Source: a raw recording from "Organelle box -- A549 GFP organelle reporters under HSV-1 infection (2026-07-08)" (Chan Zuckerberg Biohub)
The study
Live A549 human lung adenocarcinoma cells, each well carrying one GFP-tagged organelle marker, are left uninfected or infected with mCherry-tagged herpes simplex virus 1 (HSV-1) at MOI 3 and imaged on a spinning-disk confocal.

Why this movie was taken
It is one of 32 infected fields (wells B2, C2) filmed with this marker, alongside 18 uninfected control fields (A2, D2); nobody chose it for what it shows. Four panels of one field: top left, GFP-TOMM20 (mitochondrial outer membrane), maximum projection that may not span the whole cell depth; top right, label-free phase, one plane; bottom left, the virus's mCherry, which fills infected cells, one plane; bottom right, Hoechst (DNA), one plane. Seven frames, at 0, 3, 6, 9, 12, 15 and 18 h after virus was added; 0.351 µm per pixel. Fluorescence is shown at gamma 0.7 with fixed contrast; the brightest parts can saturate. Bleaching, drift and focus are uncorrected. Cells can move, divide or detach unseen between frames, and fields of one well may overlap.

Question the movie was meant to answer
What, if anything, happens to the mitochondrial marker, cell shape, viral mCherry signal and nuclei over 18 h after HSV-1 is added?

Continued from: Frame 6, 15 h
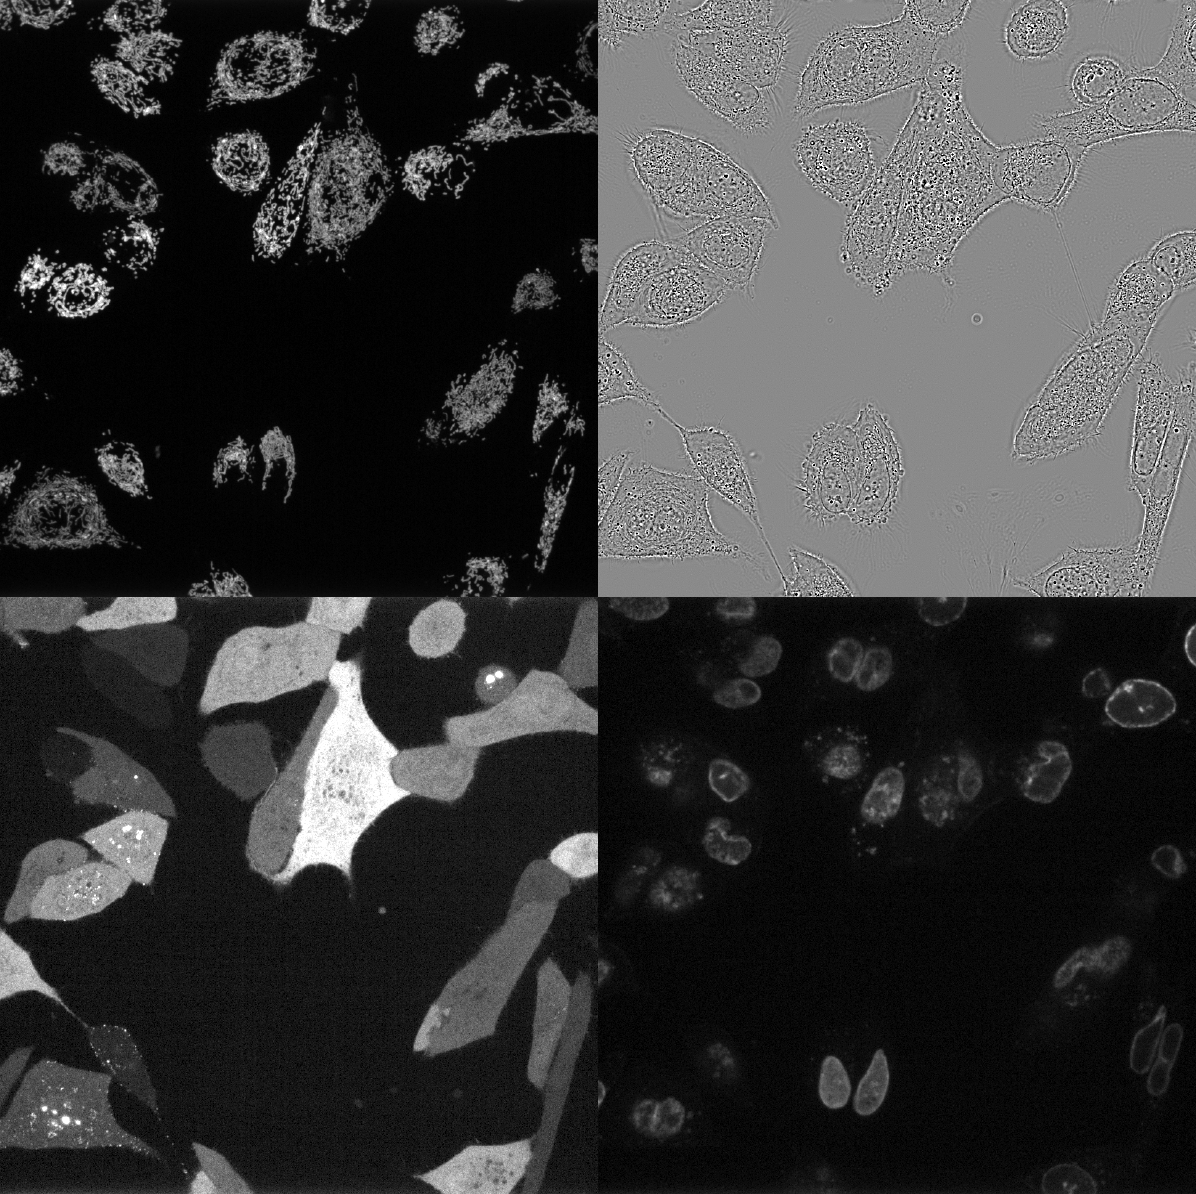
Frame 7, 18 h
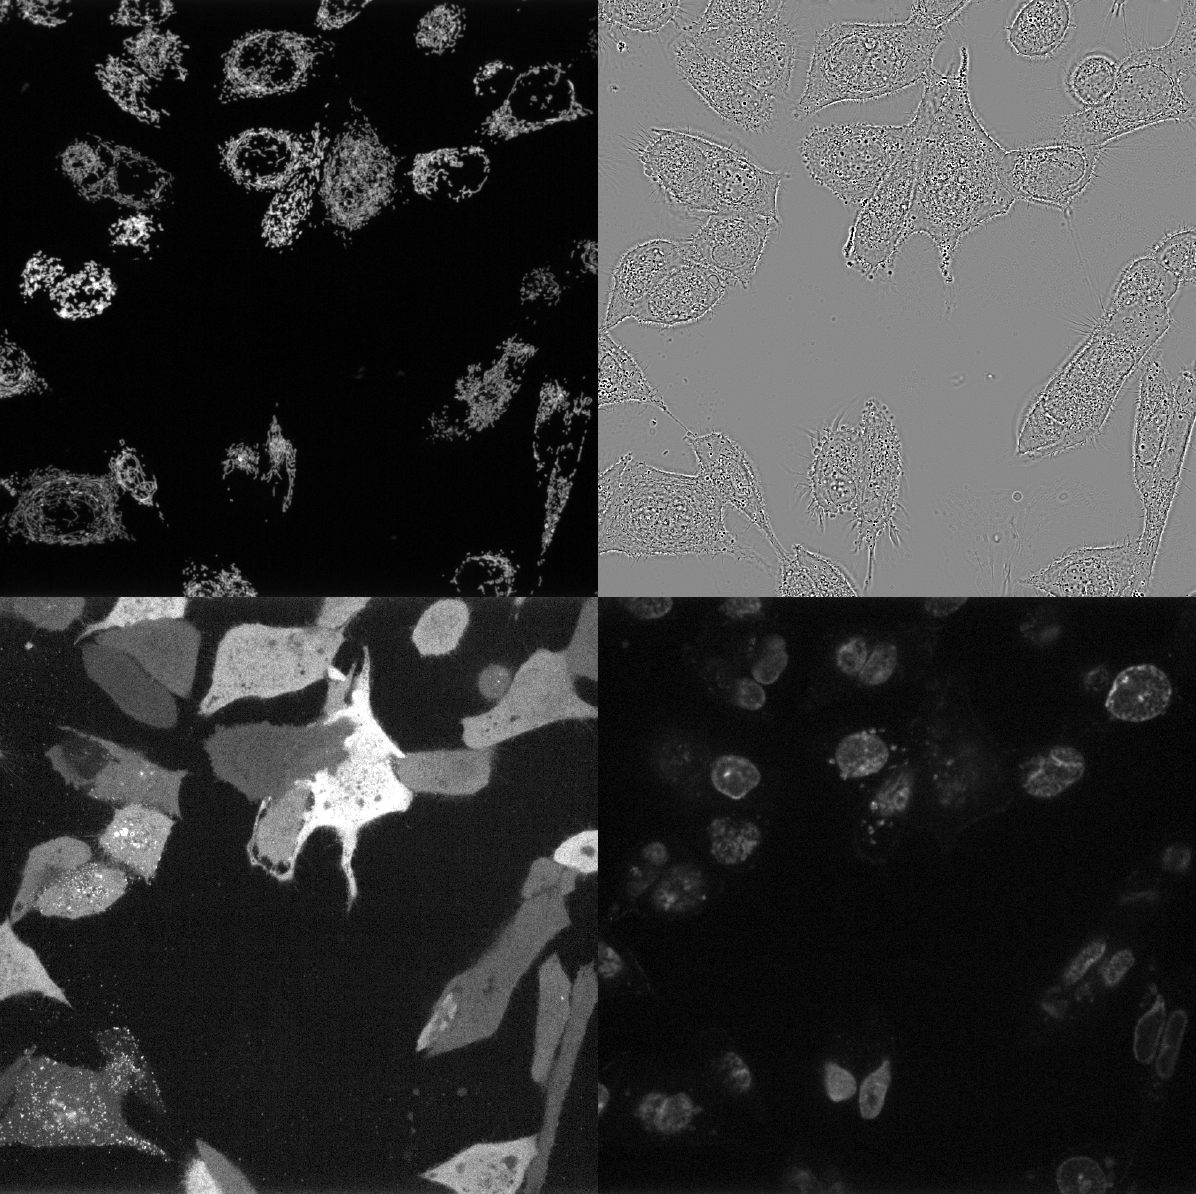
Late infection keeps mitochondria short in most cells and now brings retraction in the strongest expresser. The bright left group has gathered its short pieces into coarse clumps, while the upper-right cell, the vacuole-loaded cell's right-hand neighbour and a lower-right cell show rings or crescents around the nucleus. Perinuclear gathering is known in other HSV-1 infections (PMC6132932), but uninfected fields and this field at 0 h show the same rings and crescents, so they are not by themselves a sign of virus. The positive lower-left cell keeps long tubules, so fragmentation is not universal.

The vacuole-loaded cell is drawing into ragged arms as its dimmer left neighbour spreads against or over it; cytopathic retraction or that neighbour's movement could explain this. The upper-left pair keeps accumulating mCherry, while the pair below the gap remains negative, though its cells have retracted further and begun to separate. Most cells stay attached.

Several rimmed nuclei, including the large oval one, now look speckled and filled. A shifted optical section near the rim chromatin is likelier than recovery, since the slim right-edge nuclei here and most rimmed nuclei in another field of this well stay rimmed. The lower-left cell's large mCherry deposits have given way to scattered puncta, so my suggested coalescence was not lasting, or reflected the plane.

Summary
HSV-1 delivers DNA to the nucleus and turns the cell to making viral products; mCherry reports that expression, not entry. At 0 h, A549 cells were well spread, with short rods and tubules. Cells then retracted, mostly before detectable mCherry: cell cover fell from about 78% to 67% by 6 h and 59% by 12 h, while three uninfected fields filled in. Two cells clearly showed mCherry at 6 h, with a few fainter; about half did by 9 h, most by 12 h and nearly all by 15 h, mainly from input virus. From 9 h infected nuclei gained chromatin rims around dark interiors, as expected if replication compartments displaced host DNA. Mitochondria first lengthened at 6–9 h, even in mCherry-negative cells, then shortened in many positive cells at 12–15 h. Most cells stayed attached, although the earliest strong expresser, probably two fused cells, was retracting by 18 h. Altered fission and fusion are probable causes, but neither was measured.

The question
The movie answers largely. It clearly shows staggered mCherry accumulation (6–18 h) and chromatin margination in positive cells (from 9 h), absent from three control fields; several rimmed nuclei look filled at 18 h, probably from a changed optical section. Retraction is infection-associated: cover also fell in two other infected fields, mainly from 6 h. Its early timing leaves inoculum, viral entry and early genes unseparated. Mitochondria respond in two phases, lengthening then shortening, in all three infected fields. By 18 h the density of tubule ends only returns to roughly control values, so "fragmentation" is mainly loss of the earlier long tubules. Perinuclear rings occur in controls too. Fields within a well are not independent, and z-stacks are needed to confirm nuclear and mitochondrial changes.

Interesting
1. Mitochondria elongate before they shorten. Tubule ends per 100 µm fell from about 63 to 55 by 6 h, then rose to 67 by 18 h; controls showed no dip. Other HSV-1 infections elongate mitochondria at 4–12 h, with fragmentation later (PMC11045090), and fusion proteins OPA1 and MFN2 can be lost (preprint, PMC13585023). Moderate confidence; track single cells at shorter intervals with ICP4, active DRP1 and OPA1.

2. The pair below the gap stays mCherry-negative with evenly filled nuclei, yet its mitochondria lengthen to 9 h and compact by 15 h as the cells retract. It could be receiving signals from infected neighbours, silently infected or stressed. I am confident of the changes but not their cause. Test with viral DNA and RNA FISH, conditioned medium and interferon-pathway blockade.

3. Two separate cells at 3 h share one even mCherry outline, two nuclei and a pooled mitochondrial basket at 6 h. Virus-driven fusion is possible this early, but overlap is not excluded. Low to moderate confidence; test with membrane dyes, mixed cytoplasmic labels and fusion-defective virus.

